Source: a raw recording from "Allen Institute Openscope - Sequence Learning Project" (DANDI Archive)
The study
Head-fixed mice on a running wheel passively watch three 2 s natural movie clips (A, B, C) while a multi-plane two-photon microscope images four visual cortical areas at two depths each. Random-order sessions come before and after training sessions with the fixed order A-B-C. The project asks whether cortical neurons come to predict a learned sequence, and whether this is common to several areas.

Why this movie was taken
It is one of many recordings, not chosen for what it shows. Male mouse 684475 (102 days old, Cux2-CreERT2;Camk2a-tTA;Ai93) is 36 min into a training session with no earlier one on record, repeats 362-372 of 500. The field is lateromedial visual cortex (LM), 175 µm deep. GCaMP6f in upper-layer excitatory neurons brightens when a cell fires. Left: fluorescence, fixed contrast. Right: the same field as dF/F against each pixel's median in this clip, 0% black to +52% white; flickering speckle is noise. Clips follow back to back; A starts at 0.8 s and every 6 s after, B and C 2 and 4 s later. Mean running speed is 0 until 24 s, then 0-5 cm/s. The excerpt lasts 59.26 s, 142 frames, each averaging 4 raw frames (about 0.4 s), so fast events are blurred. Motion-corrected by the authors, cropped, shrunk and smoothed; pixels 1.2 µm.

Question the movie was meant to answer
Which cells, if any, change brightness during the repeated sequence, and is any change related to particular clips or to running?

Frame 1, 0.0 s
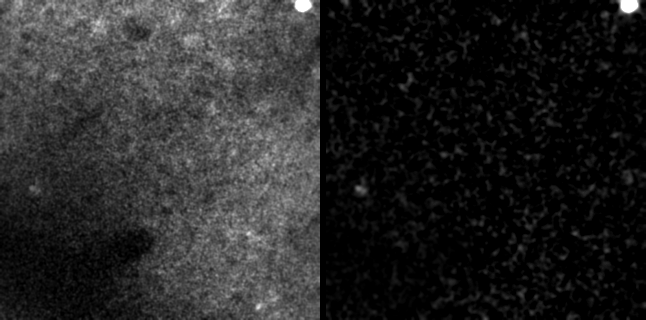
The field is a patch of layer 2/3 in area LM, a higher visual area that receives much of its visual drive from V1. Its excitatory neurons carry GCaMP6f. When one fires a burst, calcium enters through voltage-gated channels, binds the sensor and brightens the soma within a fraction of a second, then decays over roughly a second as calcium is pumped out. In other recordings, layer 2/3 cells fire sparsely and selectively, and running often changes their gain. The repeated A-B-C sequence tests whether particular cells follow a clip, or perhaps its predictable place in the order, although one fixed order cannot separate the two.

At this moment clip C is ending, the mouse is still and the network is mostly quiet. One neuron at the upper right corner is strongly active, at least about 50% above its own median, so it is probably caught in a calcium transient that began before the excerpt. A small soma or process near the left edge is weakly raised. Elsewhere, including the close-up, dF/F shows only noise. The diffuse glow is probably neuropil, dendrites and axons with resting calcium. The dark lower-left region is probably shadowed by a surface blood vessel, so silence there is weak evidence of inactivity.

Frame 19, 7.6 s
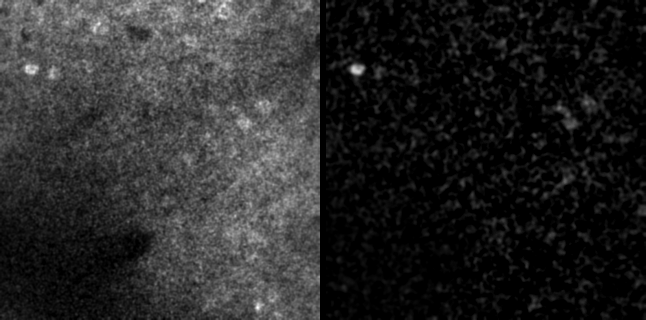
Activity passes briefly between different small groups of neurons, with quiet gaps between. The corner neuron is back to baseline by 1.3 s, consistent with a burst ending and calcium being cleared, although it sits at the field's edge, where slight tissue movement could hide part of it. The weak source at the left also fades. In clip A an upper-left neuron rises by about 30% at 1.7 s, and a small upper-right source follows at 2.5 s. Late in B, a cell beside the shadowed region rises at 4.2 s and a neuron above the centre fires strongly at 4.6 s; both are dark again as C begins.

At 7.6 s, about 0.8 s into the next A, the same upper-left neuron is active again, its rim bright around a darker centre, probably the nucleus, which largely excludes GCaMP6f. Two rises at one phase of A hint at drive by that clip, but they could still coincide by chance. Two or three clustered cells in the right half rise weakly with it, through shared visual drive or a spontaneous network fluctuation. The mouse is still, so running cannot explain any of this.

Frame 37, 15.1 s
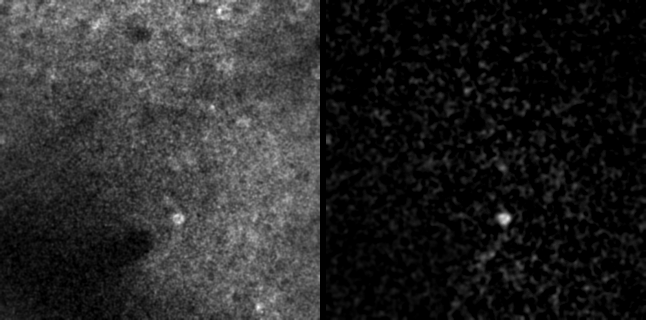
Several neurons now show hints of being tied to the sequence. The upper-left neuron falls silent by 8.4 s, then fires strongly at 13.9 s, 1.1 s into A, its third rise at this phase; a second upper-left cell joins it, as it did at 8.0 s. The weaker companions on the right do not clearly return, so their shared rise may have been a chance fluctuation. Late in B, the cell beside the shadow is active at 10.1 and 10.5 s and the neuron above the centre fires strongly at 10.5 s, repeating the pair seen late in the first B. A neuron just below the centre is barely raised at 8.8 s, as B begins, and strongly active at 15.1 s, 0.3 s into the next B. Visual drive could explain all three, and so could learned anticipation of the coming clip; so few repeats cannot exclude coincidence.

Other cells take brief turns: a right-edge one at 8.0 to 8.4 s in A and a lower one at 12.6 s, late in C. A top-edge cell bursts at 12.6 s and again at 13.9 s, dimming in between, while a separate source cut by the top edge lights up at 13.4 s. The mouse is still, so running is not needed for any of this activity.

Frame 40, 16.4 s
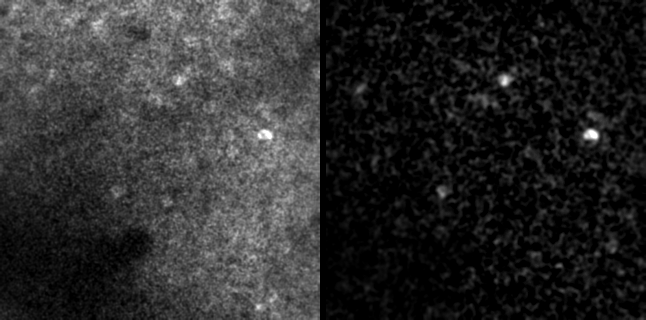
The network goes from one active neuron, through a near-silent gap, to a small group late in clip B. The neuron below the centre loses most of its signal between 15.1 and 15.6 s, leaving a faint rim. So its firing was probably a short burst around the A-to-B change, not a sustained response to B, with calcium cleared and GCaMP6f unbinding within about half a second.

The cell beside the shadowed region rises weakly at 16.0 s and stays up at 16.4 s. By then, 1.6 s into B, the neuron above the centre is strongly active, and one on the right has jumped from baseline to at least about 50%. The shadow cell and the cell above the centre also fired late in both earlier B clips, so three repeats in a row favour input tied to the movie content, or to the approach of C, over a spontaneous population event. The right-hand neuron gave no comparable burst in those clips, so its recruitment is less reliable. The mouse is still, so running is not the trigger.

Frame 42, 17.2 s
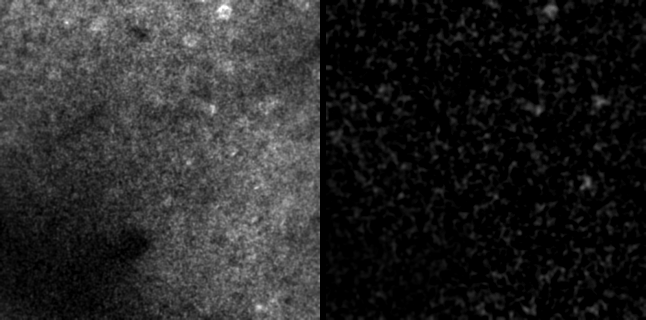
The burst group from late B shuts down as C begins, and the network returns to low, scattered activity. The right-hand neuron drops from at least about 50% to a weak residue by 16.8 s, at C onset, and is at baseline by 17.2 s. The neuron above the centre fades alongside it, and the cell beside the shadowed region is already gone by 16.8 s. This shared rapid fall suggests brief bursts that ended near the clip change, with calcium clearance and sensor unbinding setting the decay. A neighbour of the upper cell, barely raised at 16.4 s, is clearer at 16.8 s and then fades, so recruitment was slightly staggered.

At 17.2 s, 0.4 s into C, a top-edge neuron is modestly raised. If it is the top-edge cell that rose at 11.3 s, a similar phase of C, it becomes a candidate for C-related drive. Three fainter sources on the right are close to noise. The mouse is still, so running does not explain these changes.

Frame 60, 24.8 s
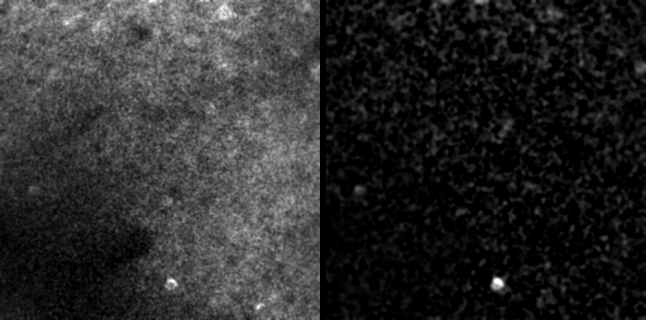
LM is now playing out an ordered relay, with different neurons taking their turns at particular points in the sequence. The upper-left neuron fires at 19.8 s, 1.0 s into A, its fourth rise at this phase, and a neighbour and a right-hand cell follow at moderate strength through 20.2 s. The cell below the centre is moderately raised at 21.0 s, just into B. The top-edge neuron is weakly raised at 23.5 s, 0.7 s into C, at the position where it was raised at 17.2 s. A lower neuron bursts at 18.5 s, late in C, and again at 24.4 s, late in the next C, staying up through 24.8 s as A begins; it is the lower cell seen at 12.6 s. A left-hand cell and a right-edge cell fire with it at 24.4 s.

These repeats make coincidence less likely. Feature-selective visual drive is the simplest explanation, though anticipation remains possible. At 22.3 s the shadow cell is strongly active late in B for the fourth B in a row; an upper cell joins it, but the earlier right-hand partner shows no strong burst, so drive varies.

Running began near 24 s, without a clear field-wide surge so far. The lower neuron's 12.6 and 18.5 s bursts came while the mouse was still, so they do not require running.

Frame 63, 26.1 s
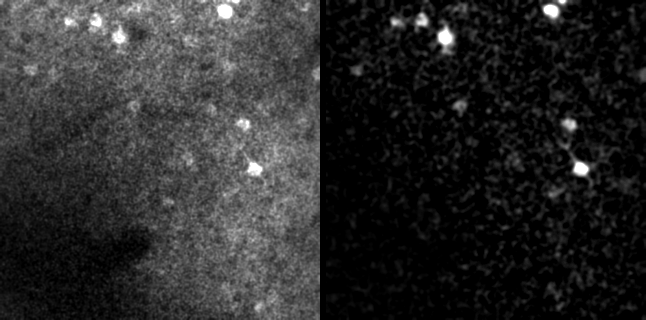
The network has moved from near silence to the largest co-active group so far, during the first A of the running bout. The lower neuron's burst is over by 25.2 s, when a source cut by the top edge is already strong. By 25.6 s, 0.8 s into A, the upper-left neuron is active for a fifth A, with two other upper-left cells. A separate cell close to the neuron below the centre also rises and has faded by 26.1 s; the neuron below the centre itself stays silent, as expected before its usual A-to-B phase.

At 26.1 s a cluster near the upper left, the top-edge cell and a pair on the right are raised, at least three of them at least about 50%. The lower cell of the right pair also shows a thin process, probably a proximal dendrite filled by calcium during back-propagating spikes.

Some members are not new: a second upper-left cell and the lower right-hand cell rose by only 20 to 35% in the two previous A clips, while the mouse was still. Their larger rise now suggests that running or arousal raised the gain of A-driven input, although one repeat cannot prove it. The unchanged surroundings argue against a field-wide surge, though running can shift tissue in depth.

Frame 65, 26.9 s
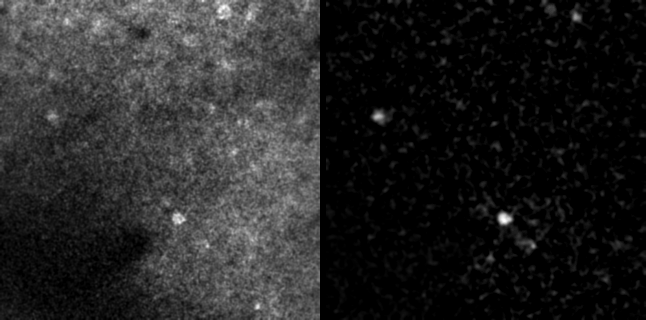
LM hands over from the large A group to a smaller set as B begins. The A group collapses together: by 26.5 s the upper-left cell and the lower cell of the right pair keep only a weak residue, and both are at baseline by 26.9 s. The process has dimmed with its soma, as expected if spiking stopped and calcium was cleared. The top-edge cell's resting ring stays visible as its dF/F falls, so in that cell lost calcium explains the drop better than tissue slipping out of focus.

The neuron below the centre then jumps from baseline at 26.5 s to strong activity at 26.9 s, about 0.1 s into B. This is its third clear rise at the A-to-B change, and the earlier two came while the mouse was still, so running is not required. With frame averaging, late-A drive, B onset and anticipation remain inseparable. A left-hand cell rises moderately with it, without an established phase.

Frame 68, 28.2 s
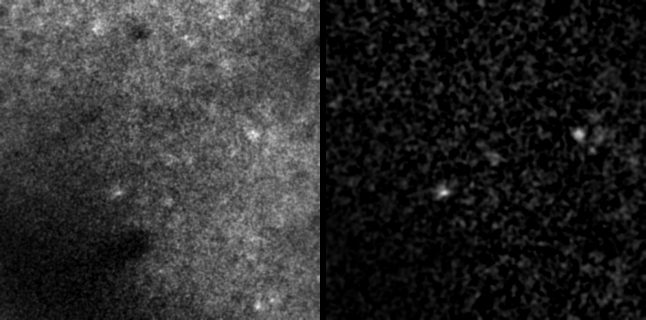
LM moves from the A-to-B response to another set of neurons late in clip B. The neuron below the centre dims at 27.3 s and is at baseline by 27.7 s, again a short burst that does not last through B. The left-hand cell stays raised through 27.3 s and then drops out, while a cell near the right edge brightens clearly only at 27.7 s.

A right-hand neuron then rises at 27.7 s and strengthens at 28.2 s, when the cell beside the shadow also becomes strongly active, 1.4 s into B. By position, this is the shadow cell's fifth rise late in B, one in every B so far. The right-hand neuron sits beside the cell that burst at 16.4 s, roughly one soma away, so it is a different neuron; it was weakly raised at a similar phase at 21.9 s. Their staggered onsets suggest separate responses to the unfolding movie, although anticipation of C remains possible. The earlier late-B bursts came while the mouse was still, so running is not required.

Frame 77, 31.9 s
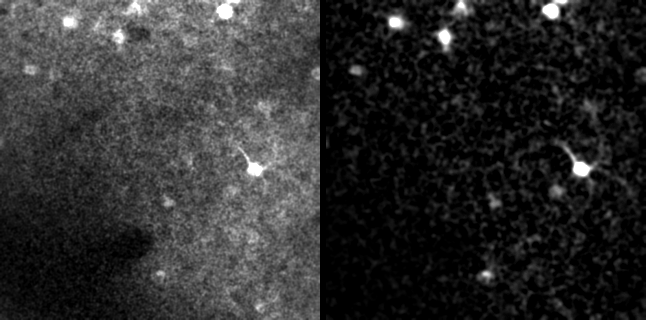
LM passes through late B and C with only a few brief responders, then recruits a large group of neurons again in clip A. The shadow cell and its right-hand partner shut down around the B-to-C change. At 30.3 s, 1.5 s into C, a left-hand cell and a right-edge cell are strongly active, as they were together at 24.4 s late in the previous C, and both fade over the next two samples as calcium is cleared.

By 31.9 s, 1.1 s into A, an upper-left cluster, the top-edge cell and a right-hand neuron are at least about 50% above their medians. The right-hand neuron's calcium-filled dendrite identifies it as probably the cell seen at 26.1 s, so this large group recurs at a similar phase in two successive A clips, after weaker rises by some members in earlier ones. That favours A-driven recruitment over a chance event. Both large repeats fall in the running bout, so higher gain with running or arousal is plausible but not proven.

The top-edge cell, only faintly raised at 29.4 s in C, is strong here, which weakens the idea that it prefers C.

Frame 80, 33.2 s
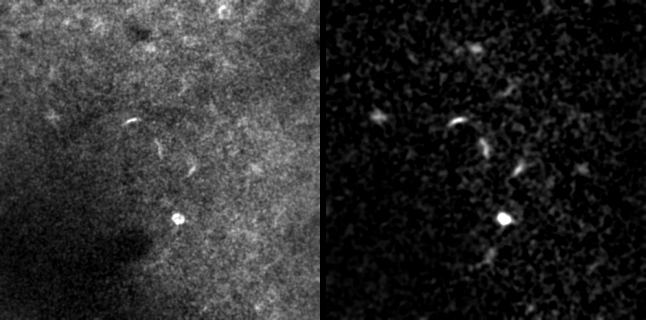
LM hands over from the A group to a small B-onset set, as it did one cycle earlier. The upper-left and top-edge cells are already falling by 32.4 s and near baseline by 32.8 s. The right-hand neuron fades more slowly: its dendrite has dimmed by 32.4 s while its soma stays strong. A thin process, with more membrane per volume, could clear calcium faster, but the soma is above the display limit, so its own early fall would be hidden.

The neuron below the centre is barely raised at 32.8 s and strongly active at 33.2 s, 0.4 s into B, its fourth clear rise at this phase. A left-hand cell is moderately raised again, this time already at 32.8 s as A ends, so its drive may begin before B.

Three short, curved processes also light up between the centre and the upper field at 33.2 s, with a fainter fourth above them. They are probably dendritic segments crossing the plane, filled by back-propagating or local dendritic spikes, but their parent somata are unclear. A brief depth shift during running could also expose them.

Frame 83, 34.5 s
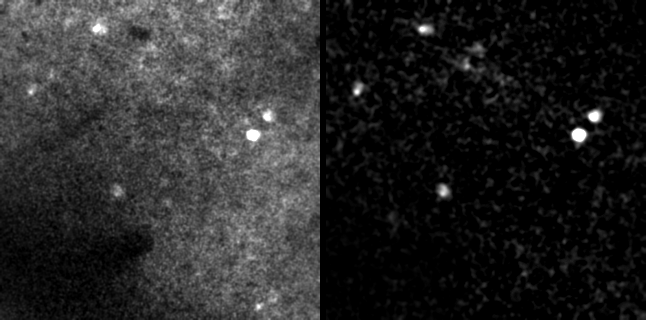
LM hands over from the B-onset responder to the late-B group. The neuron below the centre falls from strong to a faint residue by 33.6 s, again a brief burst. The right-hand neuron then jumps from near baseline to at least about 50% at 33.6 s, 0.8 s into B, and stays there through 34.5 s, suggesting continued or repeated firing, although saturated display hides any slow decay. The cell beside the shadow rises moderately at 34.0 s, its sixth late-B rise in six cycles; the right-hand neuron has now risen in three B clips in a row, from weak to strong. This favours B-driven input; anticipation of C remains possible.

A neuron up and left of centre fires at 33.6 s and is gone by 34.5 s. An upper-left cell is strong from 34.0 s, and the right-hand cell's neighbour and a left-edge cell strengthen by 34.5 s.

The curved processes outlast most of the signal in the neuron below the centre, arguing against it as their parent. They vanish by 34.0 s while the surroundings look unchanged, favouring dendritic calcium over a depth shift.

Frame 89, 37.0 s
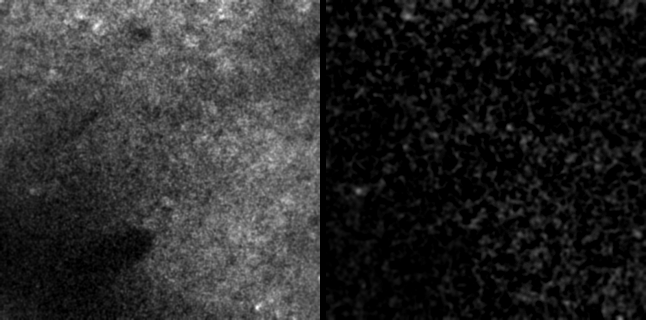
LM shuts down its late-B group as C begins and falls nearly silent, with one cell firing late in C. By 34.9 s, about 0.1 s into C, the shadow cell is at baseline, and the left-edge and upper-left cells have lost most of their signal. A small upper-right source is briefly raised then. The right-hand neuron's neighbour keeps a weak residue. The right-hand neuron itself fades stepwise until 36.1 s, so it probably built up a larger calcium load over its longer activity; a few spikes early in C could also prolong the tail.

A left-hand cell then jumps from baseline to strong activity at 36.1 s, 1.3 s into C, and is nearly gone by 37.0 s. By position it is the left-hand cell active at 24.4 and 30.3 s, so three successive late-C bursts make C-related drive likely; the right-edge partner does not return.

This quiet period within the running bout suggests that running alone does not drive the large groups. At 0.2 s into A, the A group has not yet fired, consistent with its later phase in previous cycles.

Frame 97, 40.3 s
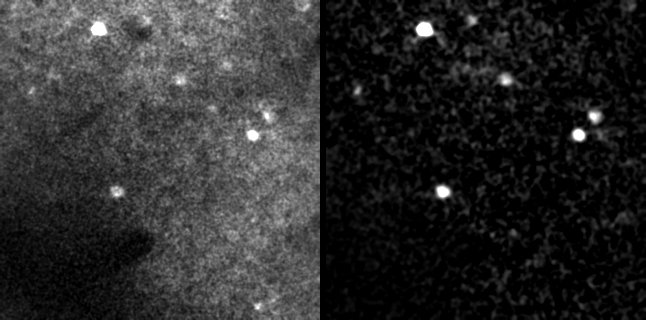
LM runs through its relay again: an A group recruited in two steps, the B-onset neuron, then an unusually strong late-B group. At 37.8 s, 1.0 s into A, the upper-left neuron is strong again, its seventh A in a row, with other upper-left cells and the top-edge cell at moderate strength and the dendrite-bearing right-hand neuron at about 50%. By 38.2 s the upper-left neuron has faded, the dendrite-bearing neuron is still strong and a right-edge cell has jumped up. The second upper-left cell is weaker than in the two previous A clips, so recruitment varies even within the running bout. This group is almost silent by 38.7 s.

The neuron below the centre is active at 39.1 s, 0.3 s into B, its fifth clear rise there, with a weak left-hand companion, and is quiet by 39.9 s. The late-B right-hand neuron, clearly separate from the dendrite-bearing A cell, then jumps to at least about 50%. At 40.3 s the shadow cell joins it for a seventh consecutive B, with its neighbour, an upper-left cell, the cell above the centre and weaker partners.

Such phase locking strongly favours sequence-related input. Feature-selective drive remains simplest; anticipation of C cannot be excluded, and running may only adjust gain.

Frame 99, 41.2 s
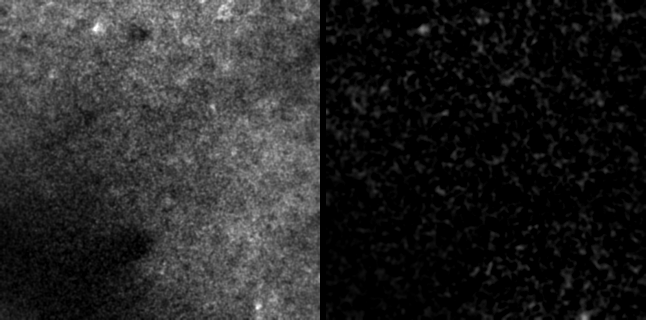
LM closes its late-B group as C begins and is almost silent 0.4 s into C, as in every cycle so far. By 40.8 s, at the clip change, the shadow cell has dropped to a weak residue, the right-hand neuron is dimmer and its neighbour is nearly gone. The cell above the centre instead strengthens from moderate to strong, then reaches baseline by 41.2 s. Its rise began before C, so late-B input could start it, as in some earlier B clips. A source near the upper-right corner appears only at 40.8 s. It was also raised at 34.9 s, at the previous B-to-C change, so it may belong to this transition, though whether B or C drives it is open.

The right-hand neuron clears sooner after the change than last cycle. It also fired for less time, which fits the idea that longer activity had built up a larger calcium load. The upper-left cell, among the strongest, keeps a faint residue. The top-edge cell shows no clear rise early in C, further weakening its C preference.

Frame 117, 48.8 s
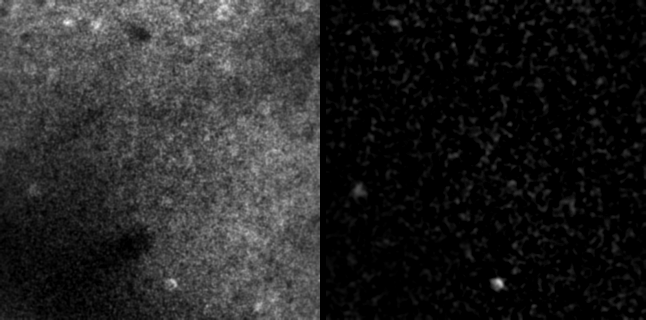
LM completes another cycle of its relay, now with the mouse standing still from about 42 s. At 42.4 s, 1.6 s into C, the left-hand cell is active for a fourth successive C, with the lower neuron moderately raised. Both return late in the next C: the left-hand cell is strong at 48.3 s and weak by 48.8 s, when the lower neuron is raised at the C-to-A change. This makes late-C drive more likely, though anticipation of A remains possible.

Between these, the upper-left neuron fires strongly 0.9 s into A, again without a miss, and at 44.1 s the dendrite-bearing neuron reaches nearly 50% while the mouse is still. So running is not required for a strong A response. Fewer partners join, and weakly, so the A group is smaller than in the running A clips. The neuron below the centre is moderately raised just into B, its sixth clear rise. By 46.2 s, late in B, the right-hand neuron and a cell just below and beside it reach at least about 50%. That cell is not the earlier neighbour. The shadow cell joins for an eighth consecutive B. All are at baseline 0.7 s into C. The corner neuron is modestly raised at 42.0 and 47.9 s, about 1.1 s into C.

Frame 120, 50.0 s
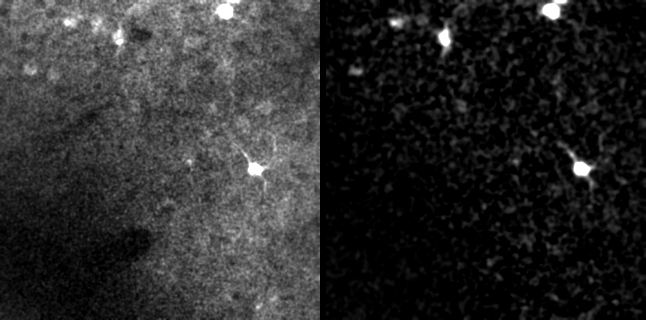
LM moves from late-C activity into another large A group, recruited in two steps, as running resumes near 48 s. The lower neuron and left-hand cell are at baseline by 49.2 s, so their bursts ended soon after A began. At 49.6 s, 0.8 s into A, an upper-left cell rises moderately and a source cut by the top edge, already up at 49.2 s, is strong. By 50.0 s that upper-left cell is fading, while the main top-edge cell, another upper-left neuron and the dendrite-bearing right-hand neuron jump to at least about 50%.

The main top-edge soma was still a resting ring when the source beside it lit up, so the earlier "top-edge cell" may merge two neighbours with different timing.

The right-hand neuron's recurrence at this phase strengthens the case for A-locked input. Calcium now fills processes on opposite sides of its soma, probably through back-propagating spikes in a strong burst. The group is larger than in the previous A, when the mouse stood still, which fits a gain increase with running or arousal. The staggered onsets suggest cells following different moments of the movie, rather than one shared surge from running.

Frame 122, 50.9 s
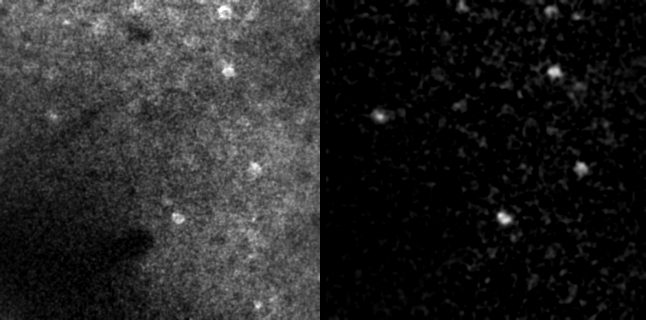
LM hands over from its A group to the B-onset set through a late-A step. By 50.4 s, 1.6 s into A, the upper-left neuron has fallen by about half and the main top-edge cell has begun to dim. The dendrite-bearing neuron keeps a strong soma after its processes have dimmed, as in an earlier A; faster clearance in thin processes could explain this, but the soma is above the display limit, which hides its own fall. A cell up and left of centre, a top-edge cell to the left and one near the right edge are clearest at 50.4 s. The first two were also raised late in some earlier A clips, so they are probably late-A responders.

At 50.9 s, 0.1 s into B, the neuron below the centre is clearly active after showing no signal at 50.4 s, its seventh clear rise here. A left-hand cell joins it, strengthening that cell's case as a companion at the A-to-B change, along with a cell above and right of centre. A sample covers about 0.4 s, long enough for a response to B onset, so late-A drive or anticipation is possible but not needed.

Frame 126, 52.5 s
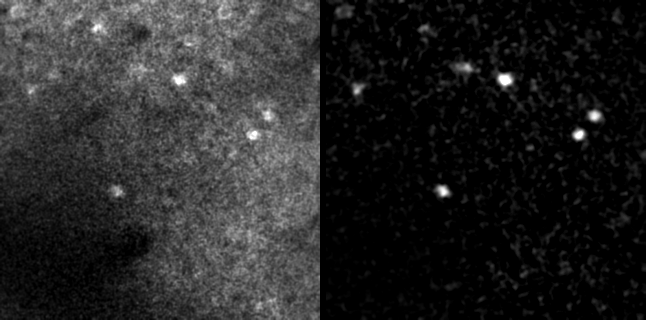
LM moves from the B-onset responder through a brief mid-B step into its late-B group. The neuron below the centre strengthens to at least about 50% at 51.3 s, 0.5 s into B, then drops to a faint ring by 51.7 s. GCaMP6f rises quickly, so the further increase probably reflects more spikes after B began, which makes a response to B itself plausible, although its start remains unresolved. Its left-hand companion holds its level at 51.3 s and then declines.

A cell up and left of centre peaks at 51.7 s, 0.9 s into B. By position it is the one active at 33.6 s and weakly at 39.5 s, so it is a mid-B candidate with unreliable drive.

The shadow cell and right-hand neuron rise at 52.1 s; by 52.5 s both are strong, and the right-hand neighbour and the cell above the centre have joined abruptly. This is the shadow cell's ninth consecutive late-B response. The staggered onsets favour cells following different movie features over one shared surge, though anticipation of C remains possible.

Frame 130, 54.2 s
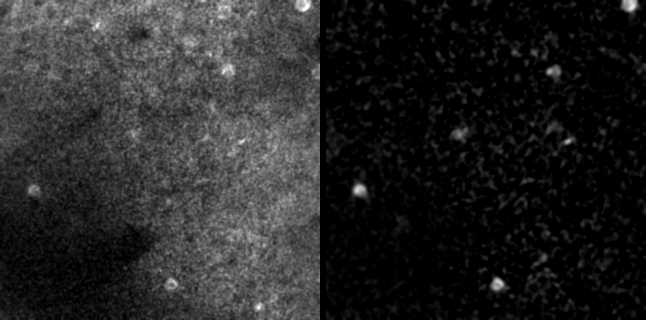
LM closes its late-B group at the start of C, goes nearly quiet, and then recruits its late-C set. By 53.0 s, 0.2 s into C, the right-hand pair is close to baseline; the shadow cell and the cell above the centre keep only residues, gone by 53.4 s. The burst therefore probably ended near the clip change, as in earlier cycles. One small upper-right source is weakly raised from 53.4 to 53.8 s.

The corner neuron then jumps to clear activity at 53.8 s, 1.0 s into C, and stays active. It was strong at 0.0 s and weaker at 24.0, 29.8, 42.0 and 47.9 s, each 1.0 to 1.2 s into C, so it is probably a C responder of variable strength, though its edge position leaves tissue movement possible.

At 54.2 s the left-hand cell fires strongly, in its sixth successive C, and the lower neuron joins it again. This strengthens the case for C-related input to both, although anticipation of A remains possible. Weaker cells at the centre and upper right, and a short process, probably a dendrite, have no established phase.

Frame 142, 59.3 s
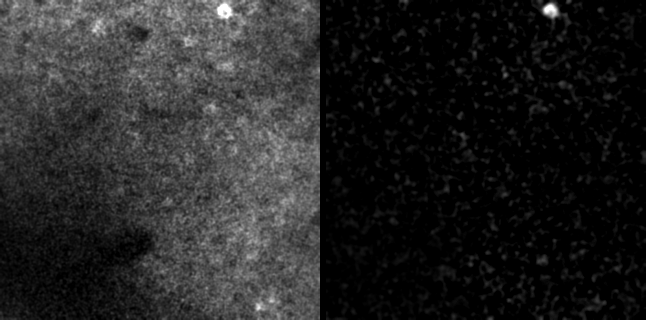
LM completes one last relay, from late C through A and B into early C, as the mouse slows and stops. The left-hand and corner cells are quiet by 55.1 s, 0.3 s into A, and the lower neuron keeps only a residue while a cell below and to its right fires. By 55.9 s the main top-edge neuron and the upper-left neuron are strongly active, the latter for a tenth A in ten, but the dendrite-bearing neuron and other right-hand sources are weak. The smaller A response fits lower gain at lower speed, though chance variation could do the same.

The neuron below the centre is silent at 56.7 s, just before B, strong at 57.2 s, 0.4 s into B, and a faint ring at 57.6 s, its eighth clear burst there. Its left-hand companion is up with it. At 58.4 s the shadow cell fires late in B, for a tenth successive cycle, with three upper-field cells. All four are near baseline or quiet 0.5 s into C.

Only the top-edge neuron is then strong, having dimmed since A. It also showed weak rises early in several earlier C clips, so it probably responds in both clips, more strongly in A. Overall, phase locking favours clip-related input with variable gain; fixed order leaves visual drive and learned prediction unseparated.

